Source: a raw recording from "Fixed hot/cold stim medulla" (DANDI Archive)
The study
The authors image neurons of live larval zebrafish while the water flowing past is warmed and cooled, to ask how medulla neurons represent hot and cold. Planes were recorded one after another, each during its own run of the same sequence.

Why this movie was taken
It is one plane (index 4) of fish 94, 5 days post fertilisation, nac -/-; Elavl3-H2B:GCaMP6s, one recording of many and not chosen for its content. The field is aimed at the medulla and can include neighbouring regions. H2B:GCaMP6s sits in neuronal nuclei; each small spot is a nucleus, brighter when its neuron is active. One grey panel, 0-1068 s, 171 frames, each a 6.3 s average (15 raw frames), so faster changes are blurred. Pixels 0.893 µm. Lightly smoothed, fixed contrast, gamma 0.75, no motion or bleaching correction; focus may drift and orientation may be rotated or mirrored. Approximate temperatures: 24.8 °C at start; cooling to 19.4 by 82 s; 24.8 by 112; 29.8 by 169; 32.6 by 225; cooling 313-413 to 19.6; 18.3 by 500; 24.4 by 547; warming 630-667 to 31.1; cooling 739-814 to 25.5 and 870-927 to 19.0; warming 981-1012 to 27.8; 25.3 by 1054; 28.2 at end.

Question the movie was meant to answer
Does activity of nuclei in this plane change with water temperature, and if so which nuclei, where and when?

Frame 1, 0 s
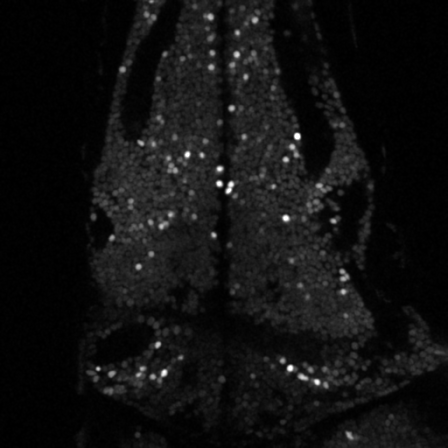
The medulla of this larva is a dense, roughly bilateral sheet of neurons on either side of a dark midline. It narrows toward what is probably the spinal cord; at the wide end a nucleus-poor band separates it from tissue that is probably cerebellar, with part of the midbrain perhaps beyond. The dark lateral pockets are probably neuropil, where axons and dendrites meet but few nuclei lie.

In other larval zebrafish work, trigeminal and spinal sensory neurons carry skin temperature into the hindbrain, where some neurons follow the temperature level and others its rate of change, helping to shape swimming and turning. Firing opens calcium channels, calcium reaches the nucleus, and H2B:GCaMP6s brightens, then fades over seconds. The temperature sequence tests whether nuclei prefer warmth, cold or change, and whether they adapt.

At 24.8 °C, with the first cooling about to begin, most neurons have low nuclear calcium. A sparse minority is bright: a compact group flanking the midline, scattered medullary cells, a few at the lateral edge, and rows in the probable cerebellar tissue. These may be tonically active, recently active or simply rich in the indicator; one frame cannot tell, so none can yet be called thermosensitive.

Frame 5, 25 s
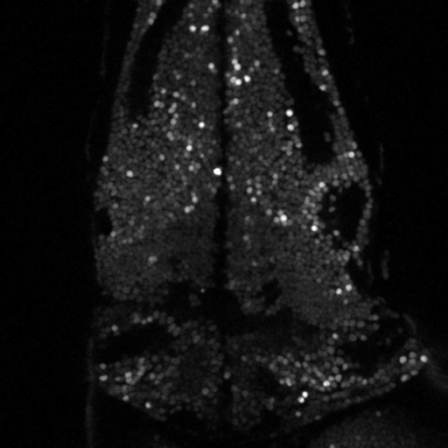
The optical section is passing into a different layer of the hindbrain, so most of the apparent change in activity here is a change in which neurons are sampled. The anatomy itself shifts: the probable neuropil pocket on one side shrinks, nucleus-free gaps open beside the midline near the probable cerebellum, and the bright rows there give way to a broader field of moderately bright nuclei. The compact midline group goes from four bright nuclei to a single bright spot by 13 s, too abruptly and with too much surrounding reshuffling to be read as neurons falling silent.

By 19 s the tissue outline has largely settled. From then to 25 s, a few nuclei beside the lateral neuropil and within the medulla brighten, perhaps from rising calcium as the water cools, but sharper focus could do the same. No cold response can be assigned yet, and the bright cells at 0 s are not a valid baseline for those now in view.

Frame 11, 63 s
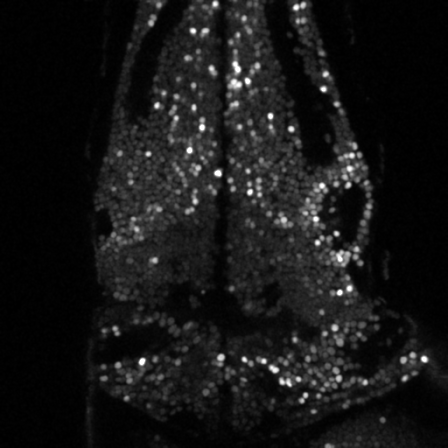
As the water cools toward 19.4 °C, neurons lining the lateral neuropil pocket raise their nuclear calcium together and hold it. Those at its spinal-side edge brighten from about 38 s, and a cluster at its cerebellar-side corner is strong by 57-63 s. A weaker group brightens beside the small pocket on the opposite flank, suggesting a bilateral response sampled unevenly by a tilted plane. The pockets keep their shape, so focus now explains this less well than rising activity. These neurons probably receive cold-driven input, perhaps trigeminal, though this plane cannot trace it.

A second group joins them: a column flanking the midline toward the spinal cord strengthens steadily from about 44-50 s, early in the fast cooling, so cold-linked drive also reaches medial neurons. Scattered medullary cells brighten, while one beside the long neuropil strip dims by 44 s. From 50 s, a midline cell and a row in the probable cerebellum also rise. Medullary nuclei smear lengthwise at 31-38 s and slightly at 57 s, probably because the fish moves, so motor activity or arousal could contribute. Cooling rate and cold level are still inseparable.

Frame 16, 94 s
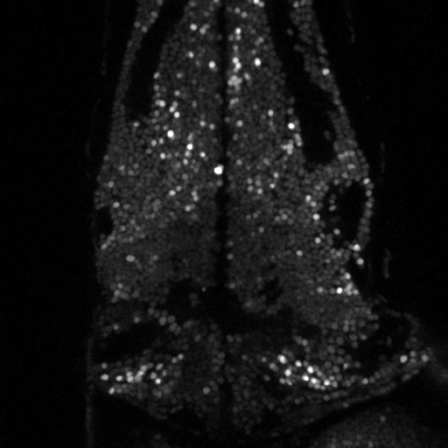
The neurons lining the lateral neuropil pocket lose their shared activation as the water turns from cooling to rewarming. They hold high nuclear calcium through 82 s, dim at 88 s and fall sharply by 94 s; the weaker group on the opposite flank and the spinal-side column flanking the midline fade with them. The pocket and many rim nuclei remain recognisable, so slight drift probably does not explain this. The timing strengthens the case for cold-related input. The water at 94 s is probably still well below baseline, so falling temperature may drive these cells more than cold itself, although adaptation remains possible and indicator decay blurs the moment their input dropped.

Other neurons take the opposite course. A small cluster beside the long neuropil strip grows from about 75 s, too early to be purely a warming response. Scattered cells in the opposite medulla and compact groups on both sides of the probable cerebellum strengthen by 88-94 s, while a more medial cerebellar row fades. These may respond to warming or movement. The midline cell stays bright throughout, so it does not follow the turn.

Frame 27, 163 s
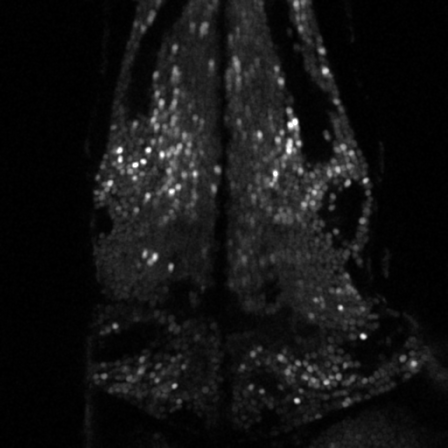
Neurons on both sides of the medulla are suddenly recruited partway through the first warming ramp, after a quieter period. From 107 to 151 s, with the water holding near baseline until about 142 s and only then climbing, only scattered medullary cells brighten or fade. The strip-side cluster begins to rise at 157 s, and by 163 s, near 29 °C, calcium is high in a lateral group on one flank, in that cluster beside the long neuropil strip on the other, and along the medial and spinal-side rim of the pocket. The tissue outline holds and many lateral nuclei stay round and sharp, so a focus change is unlikely to explain it all.

Medial nuclei smear lengthwise in the same frames, so the fish probably moved. Heat may have driven these neurons, crossed a threshold that triggered swimming, or merely coincided with a bout.

The cerebellar groups suspected of warming responses fade by 107 s and never regain their 94 s strength, which weakens that idea. The midline cell fluctuates without tracking temperature. The pocket's cerebellar-side corner stays weak, so its rim probably contains mixed response types.

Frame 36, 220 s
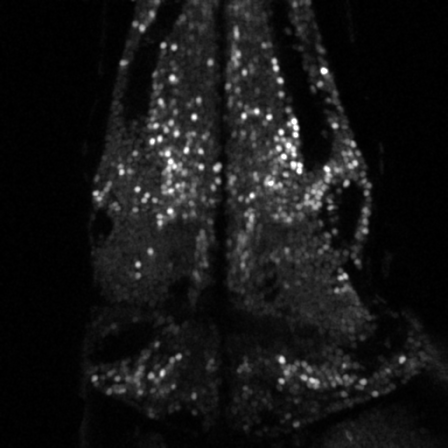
Heat now sustains a bilateral population in the medulla, and a wider set of neurons joins as the water nears 32.6 °C. The cluster beside the long neuropil strip and a matching column on the opposite side stay bright from 163 s onward. Both remain so at 188-201 s, when the nuclei are sharp and the fish is probably still, so movement artefact cannot explain them. The water eases from about 29.8 to 28.6 °C between 169 and 200 s, so continuing warming cannot be what holds them up; the warmth level is the better explanation. The lateral flank group bright at 163 s has largely faded by 176 s, so it behaves more like a transient or bout-linked response.

Between 201 and 214 s, as warming resumes, many more medullary nuclei brighten on both sides, together with the spinal-side and medial pocket rim. Paired medial columns toward the cerebellum also appear by 220 s. This may be recruitment by stronger heat or by swimming, but the sampled layer shifts over the same frames, so it probably contributes. Several neurons at the pocket's cerebellar-side corner also brighten by 188 s, so that corner is not purely cold-responsive.

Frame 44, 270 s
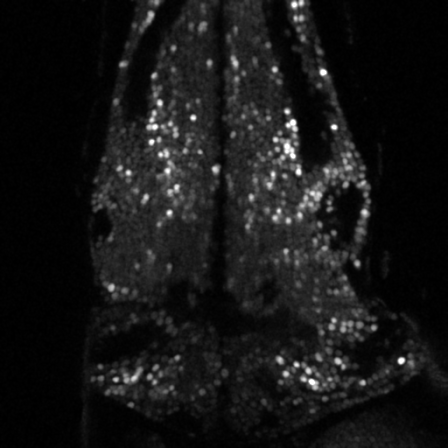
The strip-side cluster and its opposite medullary column keep their nuclear calcium high after warming has ended and the water holds near 32 °C. Cells in both remain bright at 270 s, about 45 s into the hot period and too long for indicator decay alone. With their earlier persistence while the water eased, this favours a drive from heat level over warming rate, although persistent activity or repeated swimming could also sustain it.

The wider recruitment is less durable. Many medial medullary neurons are dimmer by 251-270 s, perhaps adapting or losing swim-related drive. Nuclei smear lengthwise at 226-239 s and again at 264 s, consistent with hot water provoking movement.

The paired medial columns are brightest with the smear at 226 s and fade by 251-270 s. That would suit neurons recruited during movement, but the sampled layer also moves partway back over the same frames, so some of the medial fading may be optical. A row of nuclei at the lateral margin near the probable cerebellum appears first on one side at 239 s and on the other by 251 s. Some of that may be the shifting layer too, though the row on the small-pocket flank gains brightness gradually, as a slow response to prolonged heat would. The midline cell persists.

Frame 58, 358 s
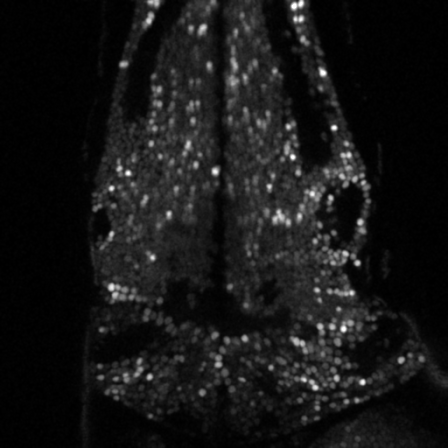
The heat-held population keeps firing until the water cools, then loses its drive well before the water is cold. Cells in the strip-side cluster and its opposite column stay bright and sharp through 327 s, when cooling has only begun, then dim by 346 s and more by 358 s, near 26-27 °C, when the cluster is at about half its 327 s level. Movement smears nuclei again, but this cluster stood out better through the stronger smear at 302 s, so input has probably fallen. This supports heat-level coding, although the fall could also reflect inhibition by cooling.

Meanwhile, neurons at the pocket's cerebellar-side corner and beside the opposite small pocket begin to brighten by 346-358 s, as in the first cooling. Because the water is still above baseline, they probably respond to falling temperature at least as much as to absolute cold. The lateral row near the cerebellum on the small-pocket flank was already brighter by 327 s, as was its opposite counterpart, so cooling did not start either.

Nuclei also brighten across the probable cerebellum, including its midline, from 346-358 s. The same region brightens during this cooling in two neighbouring planes of this fish, recorded separately, so a cooling response is more likely here than a plane shift alone.

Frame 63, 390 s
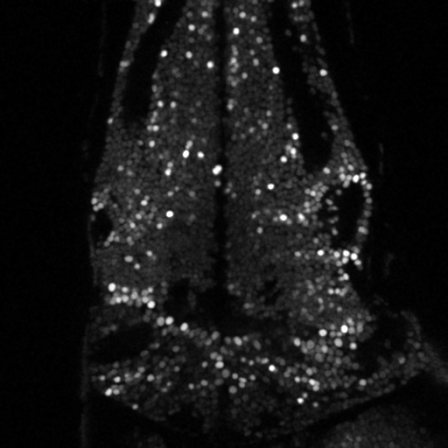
Continued cooling strengthens a bilateral population around the lateral neuropil as the water passes baseline at about 370 s and nears 22.6 °C. Neurons at the large pocket's cerebellar-side corner keep climbing and the spinal-side rim stays high, while a patch beside the opposite small pocket fills in gradually to 390 s. The same territories were active in the first cooling, so a cold-driven response now looks reproducible. Nuclei are round and sharp from 365 s, making movement a poor explanation; falling rate and cold level may both contribute. The rim was already active in hot water, so it is not purely cold-driven.

The lateral row beside the small pocket thickens, extends medially and nearly doubles its calcium, and a chain of nuclei along the cerebellar edge switches on between 358 and 371 s. The same nuclei brighten in place, and neighbouring planes of this fish show the same gain during this cooling, so these too are probably cooling responses. Both start while the water is still near baseline, earlier than the small-pocket patch, as if they sense the fall rather than the cold.

Once the smear clears, the strip-side cluster and opposite column settle near their baseline level, with several cells still bright, so the loss of warm drive was real but part of this population is active without heat.

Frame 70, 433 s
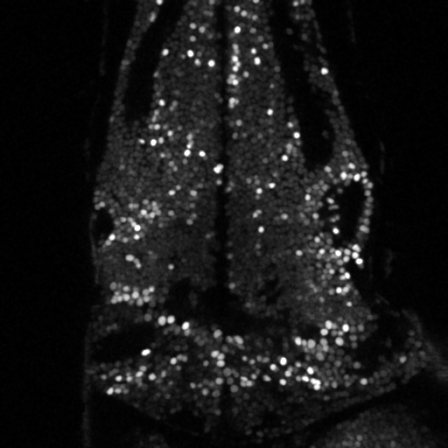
Neurons at the large pocket's cerebellar-side corner stay active after fast cooling ends at about 413 s, and more nuclei medial and cerebellar to them have joined by 415-421 s. Their calcium is still high at 433 s, with the water near 19 °C, too long after the ramp for indicator decay alone. Cold level therefore probably contributes, although the water is still cooling slowly.

Other neurons separate from them. Cells on the pocket's medial, spinal-side rim and in the adjacent medial row dim from about 415 s, consistent with sensitivity to cooling rate or with adaptation; the lateral row near the cerebellum also eases from its peak at about 409 s. Beside the opposite small pocket, activity gains a more medial cluster while an isolated medial neuron goes dark.

A column flanking the midline toward the spinal cord builds from about 396-402 s, when the water is near 21 °C, is clear by 415 s and persists, as it did in the first cooling. The strip-side cluster and opposite column stay close to baseline. The central cerebellum and its edge chain are at their brightest about 415-427 s. Nuclei stay sharp and the layer is steady throughout, so these are probably cold responses rather than drift.

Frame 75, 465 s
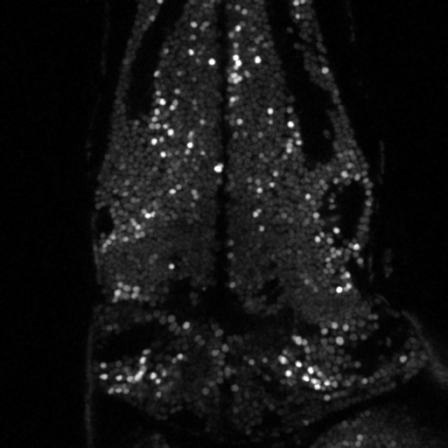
The neurons around the lateral neuropil lose much of their cold-evoked activity even though the water is still cooling slowly below 19.5 °C, so the response is probably adapting. The large pocket's spinal-side rim eases first, from soon after fast cooling ended, and its cerebellar-side corner follows from about 427-434 s; both are at half their peak or less by 465 s, with only a few corner cells still bright. The lateral row on the opposite flank falls just as far, but the patch beside the small pocket loses only about a quarter, so the two flanks do not adapt equally. The rim nuclei remain visible, so lost input or synaptic adaptation explains this better than drift. The fall takes tens of seconds, too slow for indicator decay, so the drive seems to outlast the ramp but not to hold with cold level.

The midline-flanking column persists, and a few cells in the medullary column opposite the strip brighten, again suggesting mixed tuning there. Central cerebellar nuclei and the edge chain dim strongly while lateral cerebellar groups stay bright. The same fade occurs in neighbouring planes of this fish at this stage, so it too is probably adaptation, with a slight layer change adding to it by 465 s.

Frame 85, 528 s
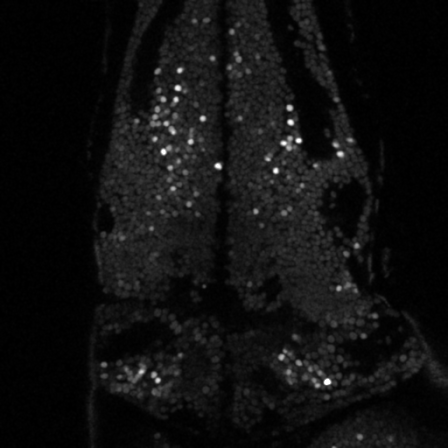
Rewarming switches off the neurons that held their calcium through the coldest water. The column flanking the midline toward the spinal cord stays bright through 509 s, dims from 515 s and is mostly lost by 528 s, near 22 °C. That supports a sustained cold drive, which warming removes or inhibits, though loss of motor drive remains possible. The patch beside the small pocket holds a steady level from 465 to 497 s, so it adapts little; it fades from 509 s and is nearly silent by 528 s. The large pocket's few remaining corner cells and the small-pocket flank's lateral row had largely faded before warming, so adaptation still fits there.

The strip-side cluster regains bright cells from 477 s, and a pair near the strip's end appears by 496 s, both before rewarming, so warmth did not start them; a slight layer change between 465 and 484 s may have brought some of them into view. In the opposite medullary column some neurons dim while others brighten by 528 s, showing mixed tuning. The outline and nuclei stay stable during rewarming, making drift a weak explanation for the medullary losses.

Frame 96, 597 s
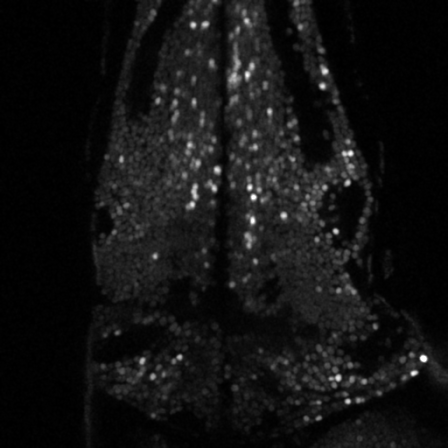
A broad medullary network switches on between 572 and 584 s, about half a minute after the water settled near 24.4 °C and before the next warming, so no programmed temperature change explains it. Through 572 s the tissue is quiet and mostly sharp. By 584 s many medial neurons on both sides are bright and smeared lengthwise, so the fish is probably swimming or struggling, perhaps driven by internal state. At 597 s paired columns flank the midline toward the cerebellum, and nuclei around the large pocket's medial rim also brighten. Similar columns accompanied smearing at 220-226 s, so their return with movement supports motor recruitment, though lateral cerebellar cells rearrange and some layer shift remains possible.

The strip-side cluster and opposite column hold nearly steady at baseline through 572 s, so they are active without heat and warmth can only add to that drive. Both lose prominence by 584 s, perhaps through inhibition during movement, although blur and displacement contribute. Their earlier temperature-linked changes may therefore partly reflect behavioural state. The midline cell dims briefly near 541-547 s and recovers, with the water close to baseline, so it also has drive unrelated to temperature.

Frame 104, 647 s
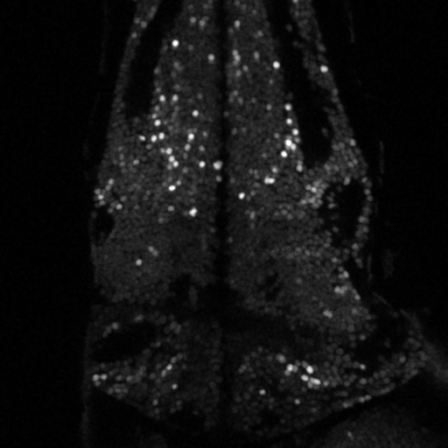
Fast warming recruits medullary neurons on both sides, adding to activity already present at baseline. The strip-side cluster and opposite column are bright and sharp at 616-622 s, before warming begins at about 630 s, so heat did not start them. By 647 s, near 28 °C, more cells light up along the strip edge and in the opposite column, and a lateral group beside the small pocket strengthens; the large pocket's medial rim is brightest a little earlier, at 635-641 s, with the movement. Similar territories responded at 157-163 s, at 27-29 °C in a ramp of much the same steepness, so recruitment at a similar warmth is reproducible, although movement accompanied both episodes and level and rate are not separated. The midline cell dims, perhaps inhibited by warming.

The paired medial columns fade between 603 and 616 s as the smearing stops, return with renewed smearing at 628-641 s, and are gone again in the sharp frame at 647 s. This takes some 6-12 s, slow enough for nuclear calcium to clear, and the layer does not shift back and forth with them, so motor recruitment explains them best. The strip-side cluster does the reverse: it regains its brightness by 616 s, once the movement ends, as if it had been inhibited during the bout.

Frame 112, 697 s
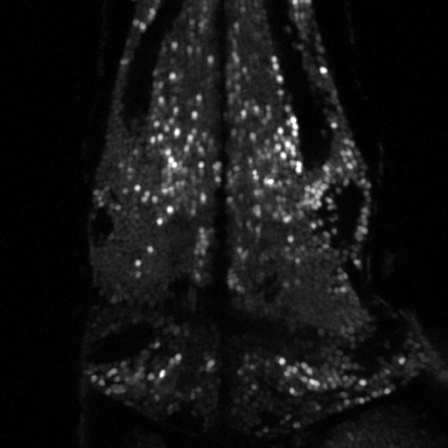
Heat recruits a larger bilateral medullary population and keeps it active after the ramp ends. Between 653 and 666 s, more cells light up along the strip edge, including a pair at its end, and in the opposite column. The large pocket's medial rim also strengthens. Most remain bright at 697 s, about 30 s after the water reached 31.1 °C, too long for indicator decay; the strip-side cluster even gains slightly on the plateau. Nuclei are fairly sharp from 666 to 691 s, so blur or a single movement bout cannot explain this. Warmth level therefore probably adds drive to baseline activity. The group beside the small pocket instead peaks around 666-678 s and then fades, suggesting rate sensitivity or adaptation.

The medial column on the large-pocket side brightens with the smear at about 654-666 s, is dim at 672 s, and both columns return by 685-697 s while the strip-side cluster stays in view. Repeated flashes alongside movement fit motor-linked neurons, more easily provoked in hot water, and a stable layer makes plane shift a minor factor. Lengthwise smearing at 697 s suggests renewed movement. The midline cell stays dim. It also tended to be dim in the first hot period, so warmth may restrain it, though it fluctuates for other reasons too.

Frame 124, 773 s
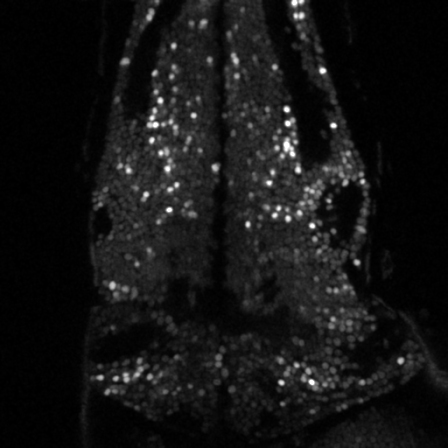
The wide medullary recruitment collapses as the water turns from holding heat to cooling. Medial neurons on both sides stay active through 742 s, then many are dim by 748 s. Recognisable cells in the strip-side cluster and opposite column remain sharp and bright in that frame, so neither blur nor a wholesale layer change explains the loss. The water has cooled by probably less than 1 °C, so falling temperature, or the end of swim-related drive suggested by smearing at 735 s, is more likely than loss of heat itself. The medial columns fade in the same step, which favours the end of a bout.

From 754-760 s the layer probably shifts: the strip-side cluster rearranges. Nuclei also fill in at the lateral cerebellar margins, and the lateral row on the small-pocket flank climbs steadily from about 729 to 773 s. That row also rose before and during the earlier cooling from hot water, and it brightens now in neighbouring planes of this fish, so a real response is likely. At 773 s, near 28.6 °C, cells along both strip edges are still bright, consistent with warmth or baseline drive. A short row medial to the large pocket brightens from 760 s, while its medial rim dims. That row may sense cooling even in warm water, but the shift could have revealed it. The midline cell's return is equally ambiguous.

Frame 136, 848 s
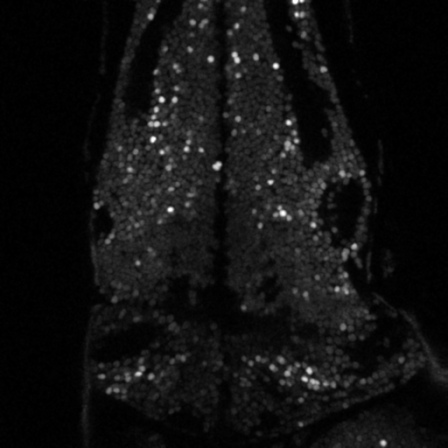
Cooling and the return to near-baseline water quiet much of the medulla, leaving a sparse active minority. The strip-side cluster weakens gradually from about 779 s, and with the opposite column is clearly dimmer by 810 s, near 25.7 °C. A few recognisable cells keep firing to 848 s on the 25.5 °C hold. This fits warmth adding to baseline drive in part of each group.

Not everything falls with the heat. The lateral row on the small-pocket flank peaks around 779-811 s and fades once cooling stops, and the row medial to the large pocket is strong through 804 s, weakens from 811-817 s, as cooling ends, and shrinks to a few cells. Both profiles follow the ramp, which suggests sensitivity to falling temperature in warm water, though fading warm drive could contribute to the medial row.

The large pocket's cerebellar-side corner gains only scattered bright cells, and its rim mostly dims. Its neurons probably need steeper cooling or colder water to respond strongly. The midline cell brightens as the water cools to 25.5 °C and eases slightly on the hold, so it may be held down by heat rather than indifferent to temperature.

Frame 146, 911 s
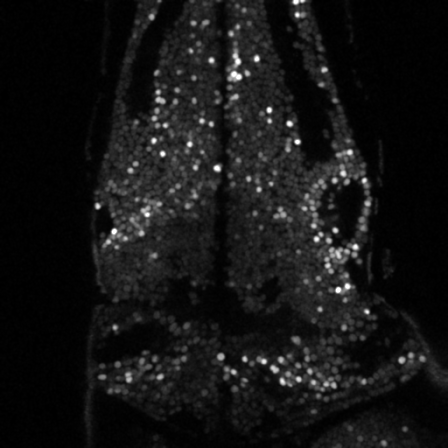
Renewed cooling recruits the cold-responsive population around the lateral neuropil for a third time, on both flanks. It stays quiet on the 25.5 °C hold, and little has changed by 880 s, ten seconds into the ramp. By 892 s, near 22.5 °C, neurons around much of the large pocket's rim brighten; its cerebellar-side corner and the band running medially from the small pocket fill in more gradually to 911 s. Cooling within warm water barely recruited these cells, so they probably need colder water as well as, or rather than, a falling temperature, though this ramp is also steeper.

The spinal-side column flanking the midline also switches on for the third time, clear by 892 s and still strengthening at 911 s. It again leads the pocket groups, as in the first cooling, so it may have a higher temperature threshold or respond early to the fall. The lateral row near the cerebellum, so bright when the water fell from 32 °C, stays dim, so its response probably depends on the warmer start or the larger fall.

The strip-side cluster weakens between 880 and 892 s, and a slight layer shift may contribute. The midline cell brightens a little.

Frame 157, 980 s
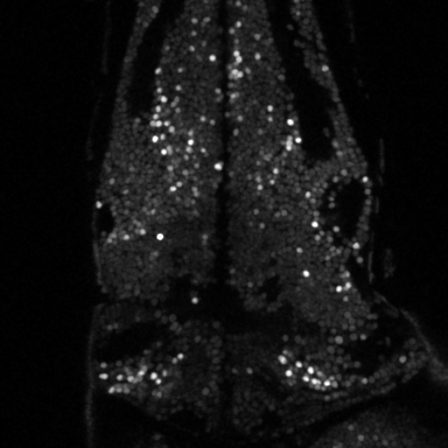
The cold-recruited neurons lose much of their activity while the water stays near 18.5-19 °C, so their response is adapting or depends partly on cooling rate. The large pocket's rim and cerebellar-side corner and the band beside the small pocket peak around 924-936 s and weaken from 942-955 s; the rim and corner are at about half their peak by 974 s, before warming begins at about 981 s, and only scattered bright cells remain by 980 s. Because the fade continues among sharp, recognisable nuclei, drift alone cannot explain it, and it is too slow for indicator decay. The spinal-side midline column adapts less, keeping about three quarters of its peak at 974 s, and dims further only as rewarming begins.

Individual neurons differ: one medial to the small pocket stays bright from 924 s, while another, medial to the large pocket's corner, rises by 980 s.

Medullary cells along both neuropil strips gain slightly by 955 s, perhaps through release from cold-driven inhibition. Central cerebellar nuclei, which brightened again in this cooling, fade over the same period. The layer stays steady, and neighbouring planes show the same fade, so this is probably adaptation as well. The midline cell persists.

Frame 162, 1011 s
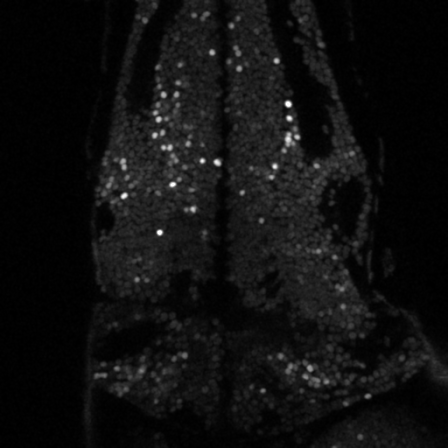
Rapid rewarming swaps the active medullary population within seconds, silencing the remaining cold-driven neurons before recruiting warm-responsive ones. The spinal-side midline column and the band beside the small pocket dim by 986 s and are mostly lost by 993 s, near 22-24 °C. The large pocket's rim empties over the same period. Because the water is still below baseline, rising temperature probably withdraws their drive or inhibits them, as in the earlier rewarmings.

From about 999 s, and clearly by 1005-1011 s near 26-27.5 °C, the lateral group beside the small pocket lights up and cells along the strip edge on the other flank strengthen modestly. Both territories also responded to the 647 s ramp, and nuclei now stay sharp, making a thermal drive more convincing than movement. The opposite column is mixed: many cells dim while a few persist.

The large pocket's medial rim does not join this time, nor do the medial columns, in keeping with their link to movement. Cerebellar rows fade on both sides, with slight drift possible. The bright cell medial to the small pocket persists. The midline cell remains visible but dims by 1005 s as the water passes 26 °C, as it did in the previous warming.

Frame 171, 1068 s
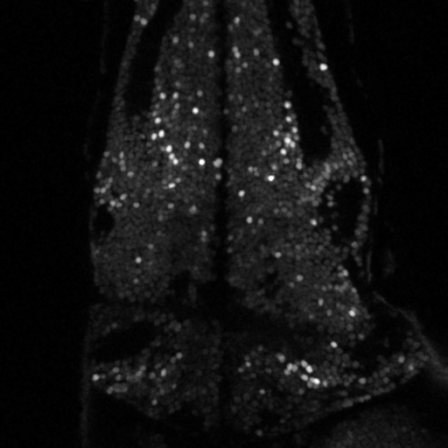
Warm-linked medullary neurons lose part of their drive around the last warm hold and cooling to 25.3 °C by 1054 s, and some regain it with the final rewarming. The lateral group beside the small pocket and a neuron next to the midline cell both fade by 1024-1030 s, starting while the water is still near 28 °C, so adaptation or rate sensitivity begins the loss. The neighbour of the midline cell is strong again at 1068 s. The strip-side cluster holds longer, dims by 1049 s near 25.5 °C, and by 1068 s it and the opposite column show more bright cells, which fits warmth level better. The midline cell runs the other way, brighter by 1049-1055 s and dimmer at 1068 s, although its changed shape at 1068 s suggests a slight layer shift.

A few cells at the large pocket's cerebellar-side corner appear by 1018 s, before cooling starts at about 1028 s, so cooling did not start them. The medial rim brightens from 1024-1030 s, peaks around 1043-1049 s and eases with rewarming; its brightest cell dims by 1068 s. Falling temperature can therefore probably drive some of these neurons even in warm water.

The bright neuron medial to the small pocket fades from 1030 s, as cooling begins.

